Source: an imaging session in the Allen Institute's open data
# Synapses that keep time with a moving pattern, and drift off the beat together

When stripes drift across a mouse's view, active synapses on these dendrites in its visual cortex receive one pulse of glutamate for each passing stripe. Most do so for at least some directions of motion, and each has its own moment in the cycle. The moments are so scattered, and the preferred directions so mixed, that the summed input is nearly steady and nearly the same for every direction.

The surprise is that the whole schedule slides. On one trial, synapses on separate dendrites all run early, and on another they all run late, typically by about 20 ms and sometimes by 60 ms or more. The cortex does not seem to be speeding up and slowing down, because at times when one direction of motion arrives late, the opposite direction arrives early. The synapses behave as though the picture had been moved by one to three degrees. They probably register small shifts of the eye, although the eye was not filmed.

## The synapses and the experiment

A pyramidal neuron in the upper layers of primary visual cortex collects thousands of excitatory synapses, from layer 4 below it, from its neighbours and from more distant regions. A fluorescent glutamate sensor on its membrane brightens wherever an axon releases transmitter, and so shows what the neuron is being told. The sensor used here, iGluSnFR4f, is fast enough to follow single cycles of a moving pattern at single synapses (Nature Methods, 2025, PMC12904790).

The dendrites lay 115 to 120 µm deep in an awake, six-month-old male mouse, and were scanned at least 130 times a second. They carried 61 distinguishable input sites: 15 on one long dendrite, 37 along three stretches of what looks like another, and 9 on short fragments, some in a second imaging plane. A site is one synapse or a few very close together. The depth and layout suggest basal dendrites of a layer 2/3 pyramidal cell, but the recording does not prove that all belong to one neuron.

The mouse stood on a wheel and had no task. After 30 seconds of grey screen it saw gratings for two seconds each, with one-second grey gaps. The stripes moved at 50° per second, so two cycles passed each second. The usable recording lasts just over five minutes and holds 83 drifting gratings in 14 directions (0° to 292.5°), six stationary gratings and four blanks. Signal sizes below are percentage increases in brightness over the grey gaps, in which the sensor was about 4% dimmer than during prolonged grey.

## Selective inputs add up to an unselective total

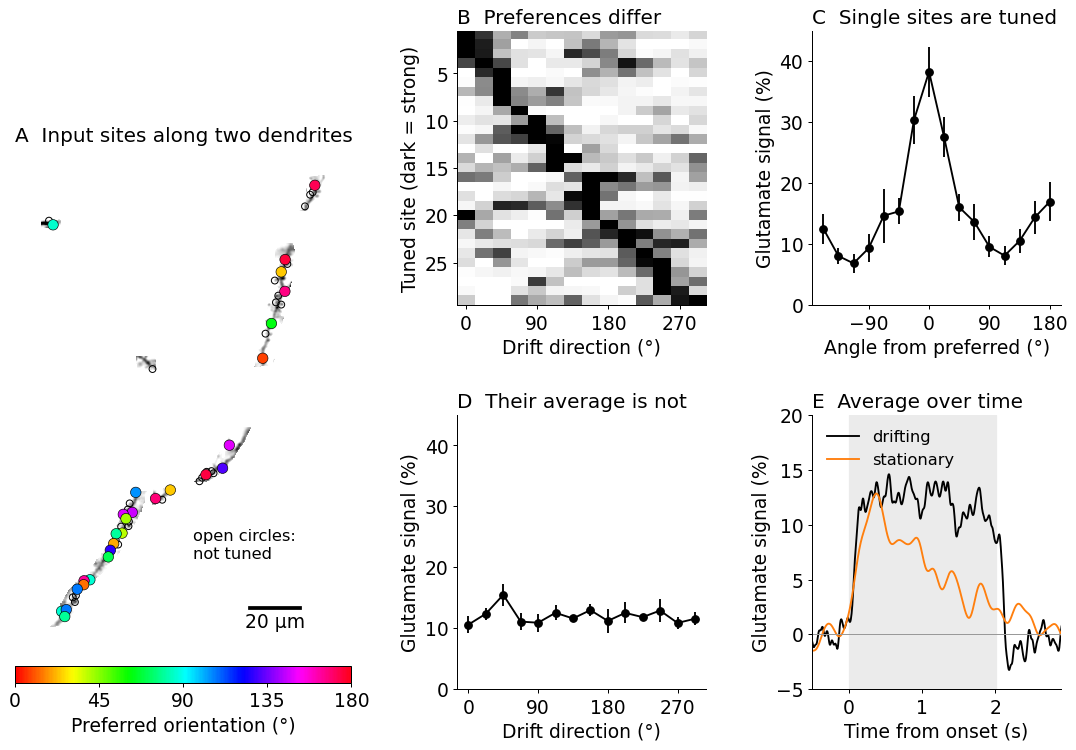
Drifting gratings raised glutamate at 50 of the 61 sites and lowered it at two. The average signal reached half its height 80 ms after the grating appeared, and settled near 12%.

Twenty-nine sites were tuned for direction. On trials not used to choose their preference, they gave 38% for the best direction, 17% for the opposite one and 9% at right angles (panel C). For any one grating, the most active fifth of all sites supplied 51% of the total response.

The dendrites did not sort these inputs. Preferred orientations covered the whole range, and tuned sites 3 to 10 µm apart were no more alike than any others on the same dendrite (tuning correlation 0.00 over 25 pairs). The average of all sites therefore stayed between 11% and 16% for every direction, with no reliable preference (panel D; p = 0.70).

Smaller groups cancelled less completely. The dendrite with 15 sites had a modest bias of its own, ranging from 5% to 14% across directions (p = 0.016), while the better sampled dendrite had none. The tuned sites on their own ranged from 12% to 24%. Neither bias was larger than a random mixture of that many inputs would leave.

Such intermingling is the known arrangement in mice, where neighbouring synapses share a region of visual space but not an orientation (summarised by Kirchner and Gjorgjieva, 2021, PMC8239006). If the receiving neuron is selective, it probably owes that to unequal synaptic strengths, to inputs on other branches, or to a spike threshold that magnifies a small bias. Glutamate release alone cannot distinguish these.

## Most inputs pulse once per stripe, and they take turns

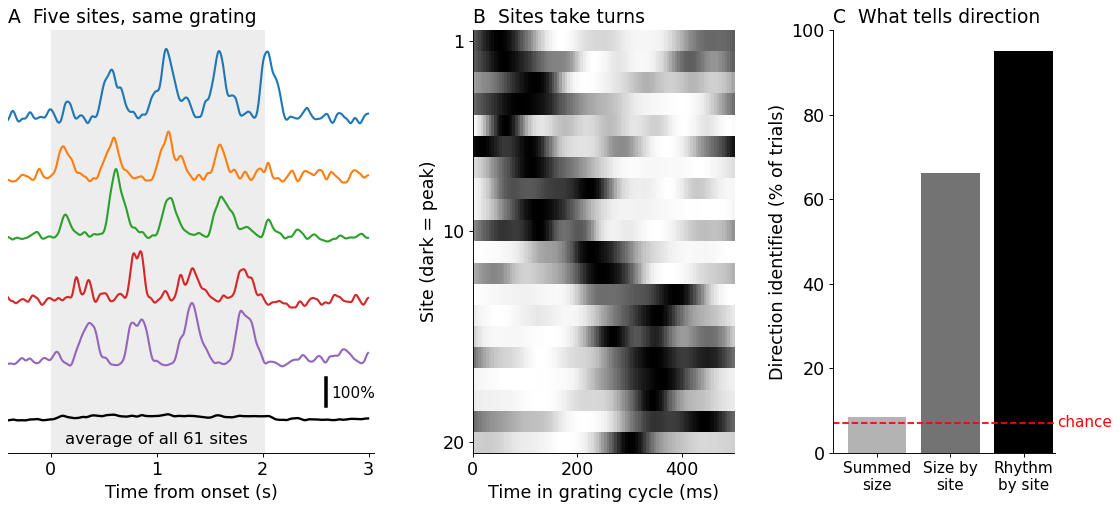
Rhythm was more widespread than tuning. Fifty-three of the 61 sites (87%) followed the grating's two cycles per second with timing that repeated across trials, including all 29 tuned sites. No site passed the same test at 1.5, 2.5 or 3 cycles per second. Any one direction drove a detectable rhythm at about half of the sites.

At its best direction, a typical tuned site roughly doubled in brightness for about 170 ms of each 500 ms cycle, then fell back to the grey level. Its pulse stood clear of background fluctuations on three cycles out of four. The amplitude of the rhythm was a median 1.25 times the mean response, and exceeded the mean at 21 of the 29 sites.

In spike recordings, a ratio above one is the conventional mark of a simple cell. Such a neuron has separate bright-preferring and dark-preferring zones in its receptive field, and fires when the stripes line up with them. Complex cells respond wherever the stripes fall. Most tuned axons reaching these dendrites therefore probably come from simple-like cells in layer 4 or layer 2/3, though their origin was not traced and axons from the thalamus also pulse in this way.

Different sites peaked at different points in the cycle (panels A and B). When their rhythms were added, only 15% of the combined amplitude survived, about the 17% expected from random timing. Cancellation was not complete for every direction: the summed rhythm was typically 0.15 of the summed mean response, but reached 0.5 for one direction.

The pattern across sites was nonetheless very informative (panel C). The size and timing of their rhythms identified which of the 14 directions was shown on 79 of 83 held-out trials, and timing alone did so on 81. Their mean response sizes succeeded on 55 trials, and the size of the summed signal on 7, which is chance. Timing works this well partly because the gratings began at a repeatable position, so the result does not show that the brain reads direction this way.

The classical recipe for a complex cell adds simple-like inputs that share an orientation but differ in timing. These dendrites have the scattered timing without the shared orientation. Whether their neuron responds as a complex cell is a guess, since its output was not available.

## Distant synapses run early or late together

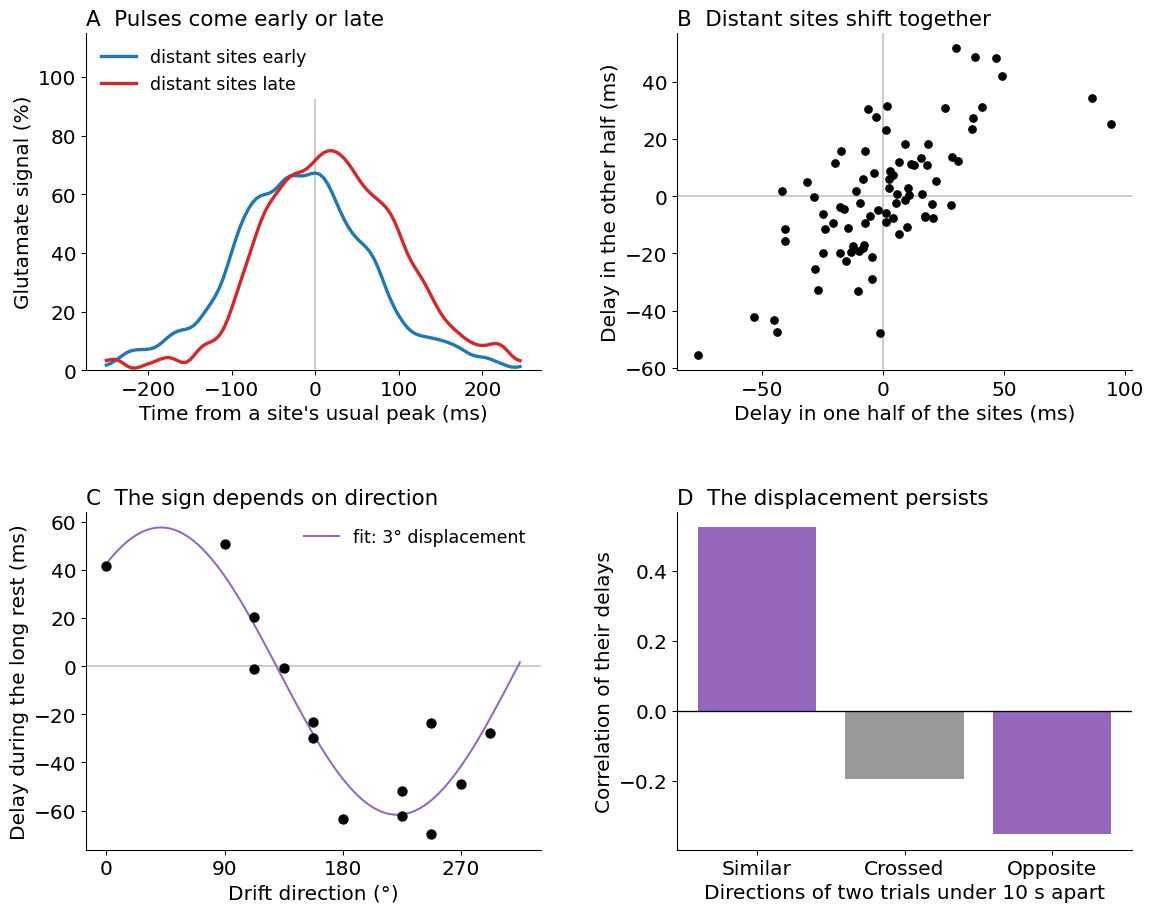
The same grating did not always produce pulses at the same time. When the sites in one half of the field were late, those in the other half were late too (panels A and B; correlation 0.69, against at most 0.42 in 5,000 shuffles of trials). This shared delay had a standard deviation of 22 ms, and the most extreme trials were more than 60 ms early or about 50 ms late.

The two long dendrites agreed with each other (0.73). Even the six sites in the second plane, scanned by a separate light path, shared the delay (0.38). Glutamate spreading between neighbours cannot act over such distances.

A delay, once present, tended to hold for the whole grating: its values in the first and fourth cycles correlated at 0.70. Something common to many presynaptic neurons, and stable for seconds, thus sets when they respond. The direction of motion shows what kind of thing it is.

## The shared delay behaves like a shift of the image

A sluggish cortex, or an error in the recording clock, would delay all gratings alike. A displaced image would not. If every receptive field moves a little to the right, rightward stripes reach it later and leftward stripes reach it sooner.

The synapses followed the second rule. For trials less than ten seconds apart, delays were positively correlated when the gratings moved in similar directions (0.4 to 0.5, depending on how timing is measured) and negatively correlated when they moved in opposite directions (−0.35; panel D). Roughly perpendicular directions gave a weaker value (−0.20). The relation had faded for trials 20 to 40 seconds apart.

A slowly wandering image position, estimated from the other trials, predicted 46% of the variance in a held-out trial's delay. None of 2,000 shuffles exceeded 19%. A slowly wandering delay that ignored direction predicted nothing. At the speed of these stripes, the typical 22 ms corresponds to 1.1° of visual angle.

The clearest episode came when the mouse stood still for 52 seconds (panel C). Compared with the same gratings at other times, the responses at 0° and 90° were then 42 and 51 ms late, while those from 180° to 270° were 24 to 70 ms early. One displacement of about 3° accounts for 88% of the variance across the 14 gratings shown in that rest. The effect does not depend on this episode alone: without it, image position still predicted 23% of the variance (p < 0.001). Movement of the brain under the microscope predicted at most a tenth of the variance in the delays.

A change in eye position is the most economical explanation. Head-fixed mice are known to move their eyes, mainly in horizontal jumps of 10° to 20° (Current Biology, 2020, PMC7284311). The shifts here do not fit that description neatly, because they were much smaller and about as large along both axes of the screen. A slow settling of the eye during rest, a change in the pupil or eyelid, or a real shift of receptive fields all remain possible. Whatever the cause, part of what looks like noisy synaptic timing behaves as an orderly report of where the pattern lies relative to the receptive fields.

## Responses are larger during movement and smallest in a long rest

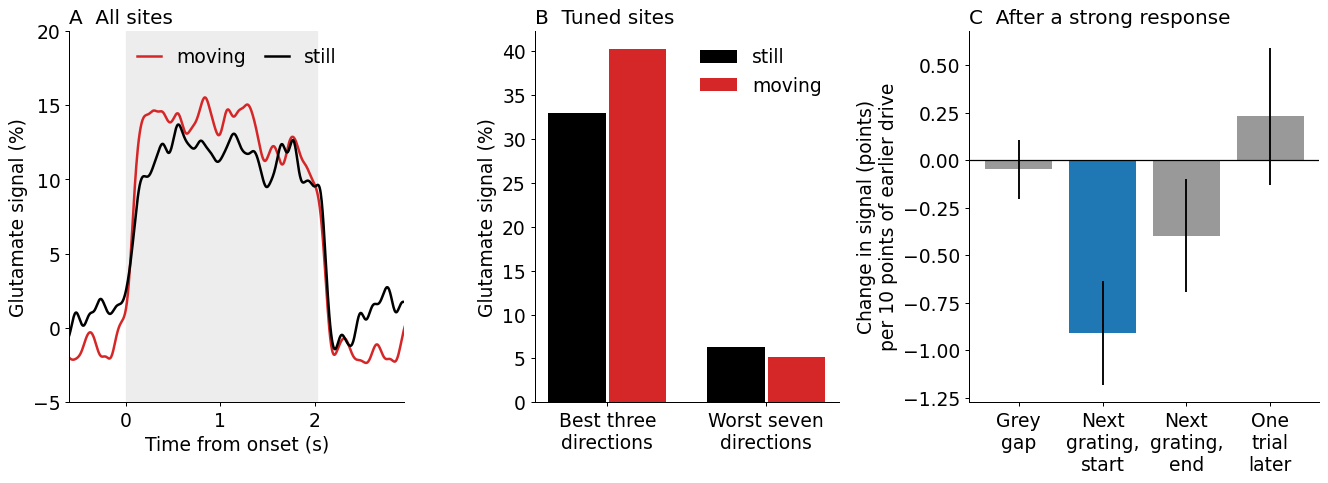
The mouse walked in short bouts, moving during 42 drifting gratings and standing still during 35. The step in glutamate from grey to grating averaged 14% when it moved and 10% when it was still (panel A). Fifty of the 61 sites changed in that direction, though only a handful did so reliably on their own. About half of the difference came from a lower signal in the grey gaps. Walking also moves the brain, and after allowance for that motion and for elapsed time the difference was no longer reliable (p = 0.1).

During the grating, the extra glutamate came from inputs that were already well driven (panel B). Tuned sites rose from 33% to 40% for their three best directions (p = 0.01) and stayed at 5 to 6% for their seven worst. This need not mean sharper tuning. Because the grey level fell, the step from the preceding gap grew even for the worst directions, from 5% to nearly 8%.

Walking itself may not be the cause. The stripe-locked rhythm was 16% larger during movement, but nearly all of that contrast came from the one long rest. Relative to its session average, the rhythm measured 1.08 during movement, 1.04 during shorter pauses and 0.76 during the long rest, then recovered when the mouse moved again. That ordering would fit a slow fall in arousal, which was not measured separately.

Locomotion is known to change response amplitudes in both the visual thalamus and the cortex (Nature Communications, 2018, PMC6242985). Here a dependence on the animal's state seems to be present already in the transmitter that arrives at the dendrite. The likely mechanism is stronger firing of the presynaptic cells when the mouse is active.

## In stillness, inputs share brief surges

Apart from their common timing, individual sites were close to independent. Trial-to-trial variations in response size correlated at only 0.03 between sites more than 3 µm apart. Similarly tuned pairs were not reliably more coupled than dissimilar ones (0.04 against 0.01). On the grey screen, fast fluctuations correlated at 0.03 for sites 3 to 10 µm apart and 0.02 beyond 30 µm, and no such pair exceeded about 0.15. No tight group of co-active synapses stood out, although measurement noise lowers all these values.

Weak coupling still adds up across many inputs. On the grey screen, the two halves of the field shared surges of glutamate lasting about 80 ms. Their correlation was 0.38 when the mouse was still and 0.18 when it moved (95% interval for the difference, 0.07 to 0.32). Brain motion would predict the reverse, and a second colour channel recorded at the same sites showed almost no such coupling (0.03). The contrast appeared both in the opening grey period and in the gaps, but narrowed without the long rest (0.35 against 0.26 in the gaps).

These surges are probably the synaptic side of the synchronised activity that cortex is known to produce in quiet wakefulness, and may include glutamate spilling from synapses on neighbouring cells. During movement, the dendrites receive their visual input against a less synchronised background.

## A strongly driven input starts the next grating weaker

The inputs tired little while the stripes kept moving. Their average fell only from 12.7% early in a grating to 11.1% near its end. With stationary stripes it fell from 10.8% to 2.7% (six trials at one orientation; panel E of the first figure). Moving stripes give each input a pause in every cycle, which may be what sustains them. When a drifting grating ended, glutamate fell halfway in about 90 ms and briefly dipped 3% below the grey level.

A small, selective memory survived the one-second gap (panel C of the last figure). For every ten percentage points by which the previous direction usually drove a site above its average, the first half-second of its next response was 0.9 points smaller (p = 0.01). Three quarters of the tuned sites showed this sign. By the last second of the grating the loss was 0.4 points and no longer reliable, so over the whole grating it was borderline. One trial later it was undetectable. The grating that came next had no such effect, as it should not.

The signal in the grey gap was unchanged, which argues against local bleaching of the sensor. The loss appeared only when the input was called on again. Depletion of releasable vesicles would behave this way, and so would adaptation of the presynaptic neuron's firing. The recording cannot separate them.

## What this session leaves open

These results come from a few dendrites in one mouse, with four to seven repeats of each direction. Sites were found by their activity, so quiet synapses are missing and the responsive fractions are probably overestimates. Isolated release events could not be reliably told from detector noise, so no release rates or probabilities are given. A patch of tissue brightened abruptly after about 311 seconds, probably the light damage that the experimenter noted, and nothing after that moment is used.

The second colour channel was meant to report membrane voltage, but its stimulus rhythm was a faint copy of the glutamate signal, about 8% of its size, as expected from leakage between colours. What the neuron made of its inputs therefore remains unknown. The inputs themselves are selective, rhythmic and together precise enough to register a displacement of about a degree, and their plain sum keeps very little of that detail.

